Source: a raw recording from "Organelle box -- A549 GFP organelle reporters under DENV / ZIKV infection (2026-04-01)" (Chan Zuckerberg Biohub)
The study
Live A549 human lung adenocarcinoma cells, each well carrying one GFP-tagged organelle marker (SEC61B, TOMM20, EEA1 or CLTA), were imaged in 3D every 6 h on a spinning-disk confocal, uninfected or infected with Dengue or Zika virus.

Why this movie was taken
It is one of 6 uninfected TOMM20 fields, the reference for 17 Dengue and 16 Zika fields. Left panel: GFP-tagged TOMM20 (mitochondrial outer membrane), a maximum projection that may not span the cells' whole depth, reduced in size, gamma 0.7, fixed contrast; the brightest parts can saturate. Right panel: label-free phase of the same field, one plane. Scale 0.352 µm per pixel. Only 4 frames, at 0, 6, 12 and 18 h after the first; no virus was added to this well (in infected wells filming began a few hours after virus addition). Cells can move, divide or detach unseen between frames. There is no correction for bleaching, drift or focus. Fields of one well may overlap and are not independent replicates. Nobody chose this field for what it shows, so it may be uneventful.

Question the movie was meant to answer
Without virus, what do the distribution, shape and brightness of the TOMM20 signal, and the number and form of the cells, look like over 18 h, and does any of it change?

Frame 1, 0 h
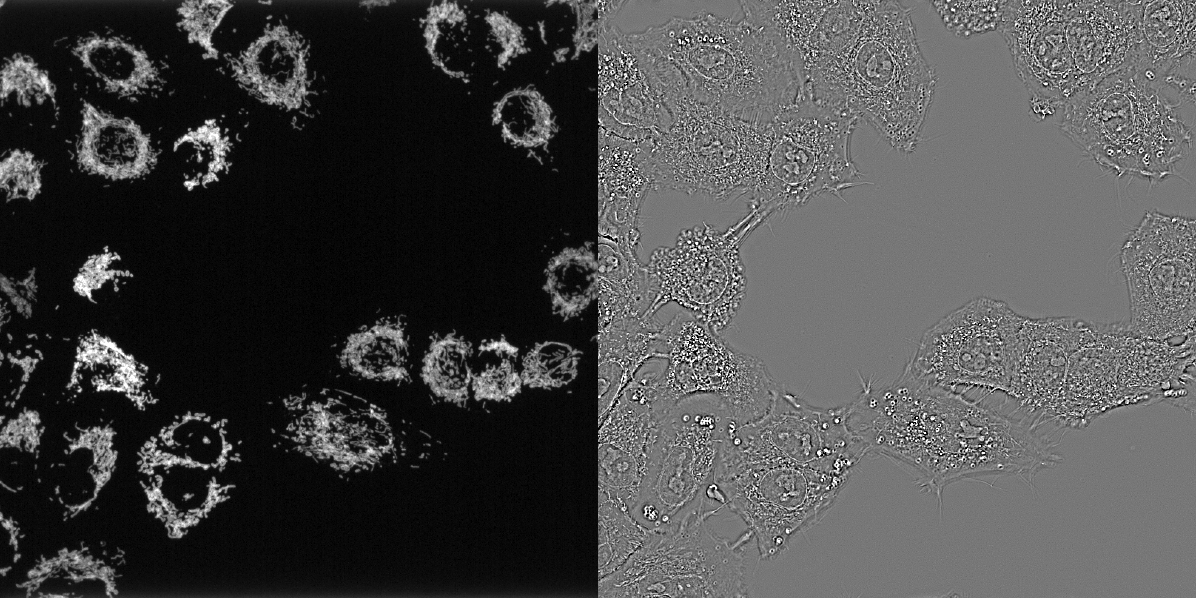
Mitochondria in these uninfected A549 cells are reported through TOMM20, a receptor subunit of the outer-membrane translocase that recognises mitochondrial precursor proteins made in the cytosol. GFP-TOMM20 therefore outlines the organelle's surface; it does not measure respiration or membrane potential. In mammalian cells generally, mitofusins and OPA1 fuse mitochondria, DRP1 divides them, and motors carry them along microtubules, so network shape reflects a running balance. This well shows how much that balance varies and drifts without virus, the baseline for judging Dengue or Zika effects.

The cells form a subconfluent epithelial sheet around open substrate, mostly flat and attached, with clear nuclei and nucleoli in phase. Most gather their mitochondria around the nucleus, leaving thin cell margins nearly empty; a few short filaments crossing one nuclear area probably lie above or below the nucleus. One elongated cell at the gap's lower edge instead spreads long filaments outward.

The population is already mixed. Several cells hold brighter, one-sided clumps of short, rounded mitochondria, some with hollow profiles consistent with swelling or ring-shaped organelles. One of these is a compact, granular cell with thin processes, possibly stressed or retracting. Brightness may reflect reporter expression or crowding, so it alone cannot indicate mitochondrial mass. Infection cannot explain this diversity.

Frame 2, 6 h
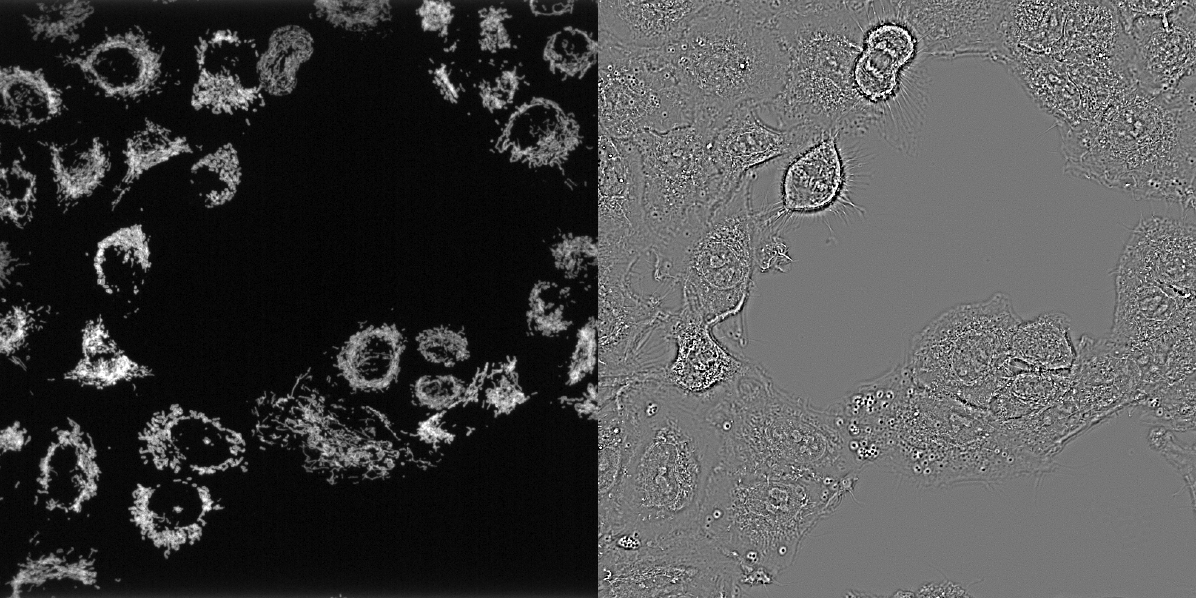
Cell division is reshaping part of this uninfected sheet. Near the top edge of the gap, a rounded, waisted cell is entering cytokinesis, held to the substrate by retraction fibres; in phase, two parallel chromosome-like bars about 8–9 µm apart flank a clear spindle midzone. Its TOMM20-marked mitochondria fill both lobes as filaments instead of ringing a nucleus, so both daughters are inheriting some. Its dimmer signal need not mean less TOMM20, because the projection may miss part of a tall cell. Two small neighbouring cells within the lower-right island could be recent daughters, but no division was seen there.

Just below the dividing cell, another has rounded up and is probably in mitosis too. A band of condensed material crosses its middle with clear zones on both sides, as a metaphase plate and spindle would, and its mitochondria, short grains in a one-sided crescent, are excluded from that region.

The compact granular cell flagged at 0 h has apparently spread, with mitochondria now partly encircling its nucleus; if it is the same cell, its earlier shape was reversible rather than dying. The elongated cell keeps its long, dispersed filaments. Open substrate has fallen from about 39% to 33% of the field, and mitochondrial form still varies mainly from cell to cell.

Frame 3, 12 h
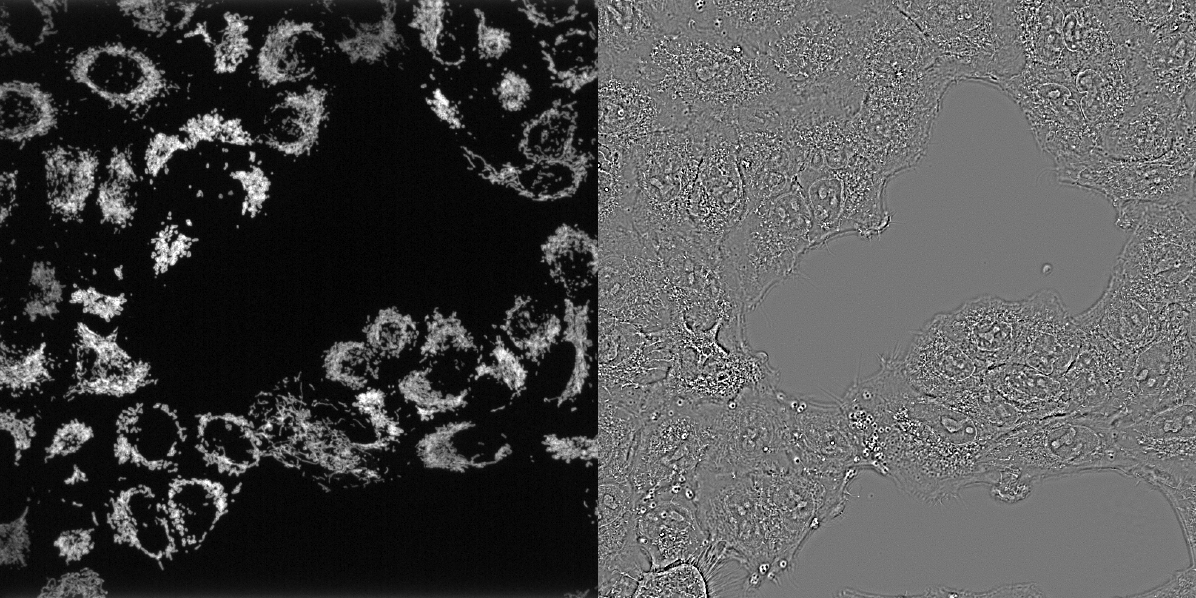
The uninfected sheet is spreading and getting more crowded: open substrate falls from about 33% to 25% of the field as cells advance into the main gap from its left, top and right sides and into the lower gap beside the lower-right island. More separate mitochondrial clusters are visible, which fits division plus cells moving in; six-hour sampling cannot split the two. The cell in cytokinesis is gone, its daughters presumably flattened into the sheet. Where the metaphase-like cell stood, two adjacent nuclei now lie side by side, probably its daughters. In the lower left, two large perinuclear rings have become four smaller ones, so both cells may have divided unseen. In the lower-left corner a rounded cell with retraction fibres may be entering mitosis.

Around the left gap margin, several cells now hold bright, one-sided clumps of short, rounded, partly hollow mitochondria, with a few isolated grains between them; the widest grains reach 1 µm or more. The probable daughter pair carries such clumps on the sides facing away from each other, and its presumed mother already had grains. Fission outpacing fusion, or swelling, could produce this form; the cells remain spread, with no clear sign of death. Other cells keep perinuclear rings, and the elongated cell keeps its long filaments. Fragmented, clustered mitochondria therefore occur without virus, apparently in more cells here than at 6 h.

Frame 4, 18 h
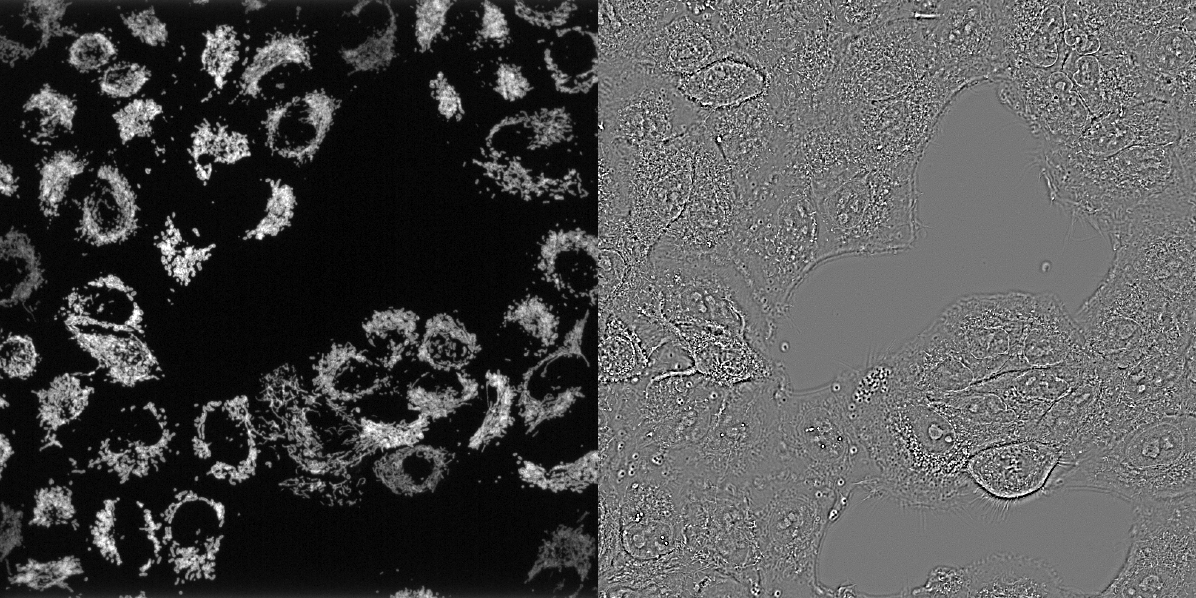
Through the last interval the uninfected sheet keeps closing its gaps and keeps cycling; open substrate falls from about 25% to 16% of the field. The left margin of the main gap has advanced and smoothed, and the lower gap has narrowed as cells enter it. At the lower-right island's edge, where a flat cell lay at 12 h, a thickened cell with retraction fibres is probably in metaphase: a compact plate-like body, with clear zones beside it, sits in the hole that its dimmer TOMM20-marked mitochondria encircle. Near the upper left, the single large perinuclear ring of the first three frames has been replaced by two small rings side by side, one in a still-thickened cell, so that cell has probably divided. The rounded cell in the lower-left corner is gone, but its division was not captured.

Around the left margin, one cluster of short, hollow mitochondria persists beside a bright crescent, and most loose grains between clusters have gone. Below them, a compact clump has apparently opened into a perinuclear ring, suggesting that clumping can reverse. The long-filament cell also persists. Over 18 h, cells became more crowded and mitochondria rearranged locally, with no uniform shift in form; median TOMM20 brightness within mitochondria ended where it began, and there was no obvious widespread death.

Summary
TOMM20 marks the mitochondrial outer membrane, so this movie reports where mitochondria are and what shape they take, not how well they work. Fusion, fission and microtubule transport set that shape in mammalian cells generally, but none was seen directly here. At 0 h, flat uninfected A549 cells bordered open substrate. Most held perinuclear mitochondrial rings, a few had one-sided clumps of short or hollow mitochondria, and one had long dispersed filaments. At 6 h, a rounded cell was in early cytokinesis with mitochondria in both lobes, while its neighbour, with a granular crescent, looked metaphase-like. By 12 h, the sheet had spread into the gap, that neighbour's place held a probable daughter pair, two lower-left rings had become four, and bright clumps appeared in several cells along the left margin. By 18 h, the gaps had narrowed further, an upper-left cell had probably divided, most loose grains were gone and a lower clump had apparently opened into a ring. A metaphase-like cell at the island's edge shows that cycling continued. The system mainly grew, divided, spread and rearranged its mitochondria locally.

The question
Largely answered for this field. TOMM20 stays mainly perinuclear in all four frames, with rings, clumps and filaments side by side. Mitochondrial groups rise by eye from roughly 25–30 at 0 h to about 50 at 18 h, including cells cut by the field edge, while open substrate falls from about 39% to 16%. A doubling time of about 24 h, reported for A549 [PMC7781920], would explain much of this rise; migration may add to it. Mitotic or rounded cells appear at 6, 12 and 18 h. Cells stay mostly flat, without obvious widespread death. Total TOMM20 signal rises about 50% as cells fill the field, but median brightness within mitochondria stays within about 8% of its starting value, with no trend. Two other fields of the same well, judged on their in-focus frames, likewise fill in while this brightness stays nearly flat. Projection depth, saturation, bleaching and six-hour gaps prevent firm conclusions about small changes, and fields of one well are not independent replicates.

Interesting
1. At 12 and 18 h, two neighbouring left-margin cells keep their mitochondria beside the nucleus, toward the gap. This could support a spreading edge, since Miro1-dependent delivery of mitochondria to the periphery supports local energy and redox signalling in fibroblasts [PMC7753203]. More simply, these are probably sisters whose clumps sit on the sides away from each other, so the layout may be left over from division. Confidence is low. Frequent imaging through division with nuclear and microtubule markers, with and without Miro1 loss, would test it.

2. One cell apparently keeps long, dispersed filaments from 0 to 18 h, with refractile vesicles clustered at one end, while its neighbours differ. Another field of this well holds a similar large, vesicle-bearing cell with long filaments, so this is a recurrent minority type. A stable state, such as low DRP1 activity or senescence, is possible. Persistence is fairly sure; the cause is a guess. Lineage tracking, DRP1 staining, senescence assays and lipid or lysosome dyes would help.

3. The 6 h cell entering cytokinesis contains filaments, although mitochondria are described as still fragmented in anaphase and elongating only in telophase and cytokinesis [PMC8595210]. The 18 h metaphase-like cell also shows a fine network, while the 6 h metaphase-like cell holds grains. Mitotic fragmentation may therefore be incomplete and vary with the form a cell had beforehand. Confidence is low from three projected cells. Minute-scale 3D imaging with a chromosome marker and DRP1 inhibition would test this.

